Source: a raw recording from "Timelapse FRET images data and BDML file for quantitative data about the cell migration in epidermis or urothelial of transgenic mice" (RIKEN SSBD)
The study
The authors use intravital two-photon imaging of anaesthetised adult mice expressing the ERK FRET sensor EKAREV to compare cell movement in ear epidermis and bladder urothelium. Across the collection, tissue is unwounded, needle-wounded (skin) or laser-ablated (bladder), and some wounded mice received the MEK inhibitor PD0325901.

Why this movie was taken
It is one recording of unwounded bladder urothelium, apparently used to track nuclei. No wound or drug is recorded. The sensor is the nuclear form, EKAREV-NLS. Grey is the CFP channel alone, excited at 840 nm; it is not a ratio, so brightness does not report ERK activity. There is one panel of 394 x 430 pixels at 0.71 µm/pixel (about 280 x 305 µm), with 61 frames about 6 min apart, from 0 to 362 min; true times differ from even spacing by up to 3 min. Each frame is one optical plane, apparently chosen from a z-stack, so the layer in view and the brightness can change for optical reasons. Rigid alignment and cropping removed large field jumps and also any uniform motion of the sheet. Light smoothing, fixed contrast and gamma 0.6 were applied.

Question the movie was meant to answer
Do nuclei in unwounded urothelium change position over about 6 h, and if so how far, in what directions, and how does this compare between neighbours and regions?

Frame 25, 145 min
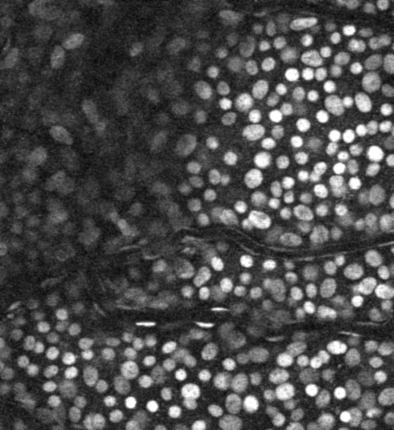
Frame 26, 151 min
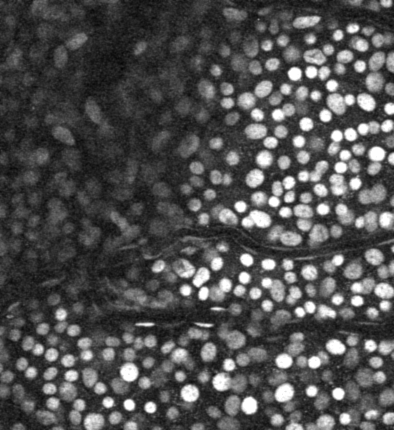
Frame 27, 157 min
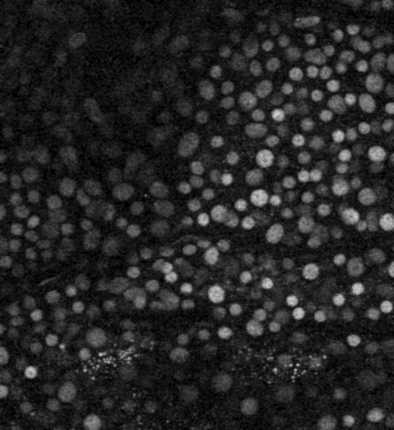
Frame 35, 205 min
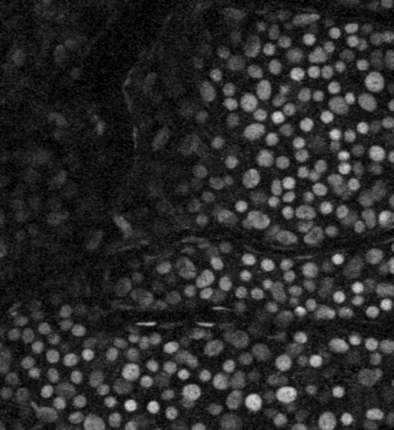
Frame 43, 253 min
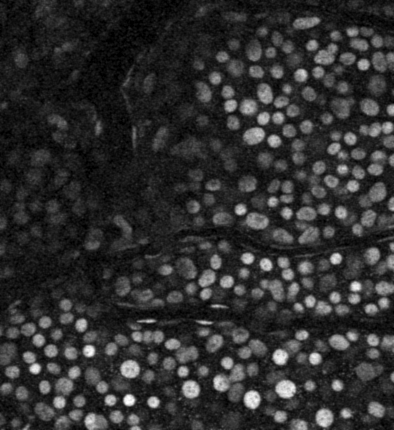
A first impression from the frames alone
A bright, deformable body travels about 20 µm between nearly stationary urothelial nuclei. Seen: from 163-169 min a bright body enters at the field edge and is C-shaped, forked, hooked, then a thin tip by 205 min. At 211 min it is a bent ribbon at least 18 µm long, narrow in the middle. It covers roughly 20 µm in 30-36 min while nearby nuclei mostly stay within 1-2 µm. Inference: this looks like a leukocyte squeezing through the urothelium without any recorded wound, so immune patrol, entry from the edge, or a response to hours of imaging are all possible. It is the only object here showing clear autonomous travel. Autofluorescent contents instead of sensor cannot be excluded.

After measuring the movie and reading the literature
One ribbon-shaped body crawls through resting bladder lining
In a mouse bladder with no recorded wound, one bright ribbon-shaped body, probably the nucleus of a white blood cell, moved about 25 µm between almost still lining cells in about 40 minutes, and a similar body then stayed near the end point, becoming smaller and rounder, for the last two hours.

One body, in one of four recordings, crawls through a bladder lining that is otherwise nearly still. The tests that would name it, a cell marker, a second colour channel and a z-stack, cannot be run here, and none of the three other unwounded recordings showed a second epithelial crawler.

What is seen: at the lower left margin the body appears at the field edge at 163-169 min and becomes a fork, a loop, a hook and then a ribbon with a fitted length of 22-23 µm. Each frame is one plane picked from a stack, so slicing could produce shape change, and does explain many disappearances. It does not explain the travel. Nuclei beside the body correlate at 0.85-0.97 among frames 29, 30, 33 and 36, against 0.09-0.19 for a deep frame, so these four share a plane. Within them the body moves 25.6 µm net in about 42 min, while local tissue shifts 0.7 µm per axis and seven matched nuclei move at most 2.9 µm. Alignment cannot produce motion relative to neighbours.

The first reader stopped too early. A body stays near the ribbon's end point to the end of the movie, moving about as little as the tissue. Its area falls from at least 64-71 µm² to 30-39 µm². This is the same cell only by inference, since deep frames 37-39 break the track. Three measurements do not help: its brightening is largely global, its skeleton length varies unevenly, and a peak-to-noise test of prior absence did not discriminate.

The best explanation is a leukocyte, about 85%, and a neutrophil, about 55%. The nearest paper I opened, PMC6387119, says neutrophils in these sensor mice are recognised by segmented nuclei and are fastest in inflamed tissue. Figure1H holds one small lobed bright body in the lamina propria region for about 21 min. Against a neutrophil are the slow net speed and the long shape. Fixed bright ribbons also exist in these movies.

The cause is untested. The group's preparation involves surgery and suction, and the body came almost three hours into recording, so irritation is as plausible as patrol. The likely source paper, Sano et al. 2018, could not be read. Neutrophil entry into infected mouse urothelium is known (PMC4810136). What is left as new is one live, unmarked example with no recorded infection or wound.

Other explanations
1. Lymphocyte, dendritic cell or monocyte, about 30%: thin ribbons and slow speed fit; loop, fork and final lobed outline favour a neutrophil. 
2. Autofluorescent or dying-cell debris, about 9%: not excluded in one channel; progressive travel between still nuclei as a continuous strand, then arrest, argue against it. The final small bright form could be a dying leukocyte. 
3. Fixed thin structure cut at different depths, about 4%: static bright ribbons exist (main near 140,333; Figure1H near 455,300 in frames 28-57), but here position changes 25.6 µm at local plane correlations of 0.85-0.97. 
4. Two different bodies before and after frame 40, about 15%, affecting only the arrest claim: deep frames 37-39 break the track; ribbons at 36 and 40 overlap in position. 
5. Alignment or sheet motion: excluded for the travel, since the local tissue shift is 0.7 µm per axis.

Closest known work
PMC6387119 (opened in passages), the nearest: same mice; neutrophils recognised by segmented nuclei, fast in inflamed tissue while intestinal epithelial cells rarely move. Differs: inflamed or other tissues; no urothelial leukocyte in the passages read. 
PMC4810136 (opened in passages): neutrophils enter and cross mouse uroepithelium in E. coli infection, needing macrophage TNF, CXCL2 and MMP-9. Same route if ours is a neutrophil; differs: infection, and histology and cytometry in the passages read. 
PMC7383902 (opened in passages): neutrophil extravasation in inflamed intestine of FRET mice; not bladder. 
PMC5112504 (opened in passages): same kind of bladder preparation, suction about 20 kPa; no leukocyte in the urothelium with the words searched. 
PMC7312419 (search abstract only): macrophages in infected urothelium. 
PMC11971313 (search abstract only): neutrophils crossing inflamed epidermis, intravital. 
PMC4042632: not in the open collection.
Left as new: one live, unmarked crawler in urothelium with no recorded wound or infection.

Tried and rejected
Shape screens of all four movies: the first attempt stopped on a software error. Repeats recovered the known body with many nuclear edges, umbrella-layer puncta and fixed streaks. The last list was not printed for the main movie, so its strictest filter has no positive control; the screens are not used as evidence of absence. Candidates viewed: Figure1G_20150219-3 near (100,223) and Figure1EF near (408,160) are fixed thin structures; Figure1H (455,300) is a static ribbon. Brightening as evidence of compaction was dropped. A peak/noise test of prior absence did not discriminate.

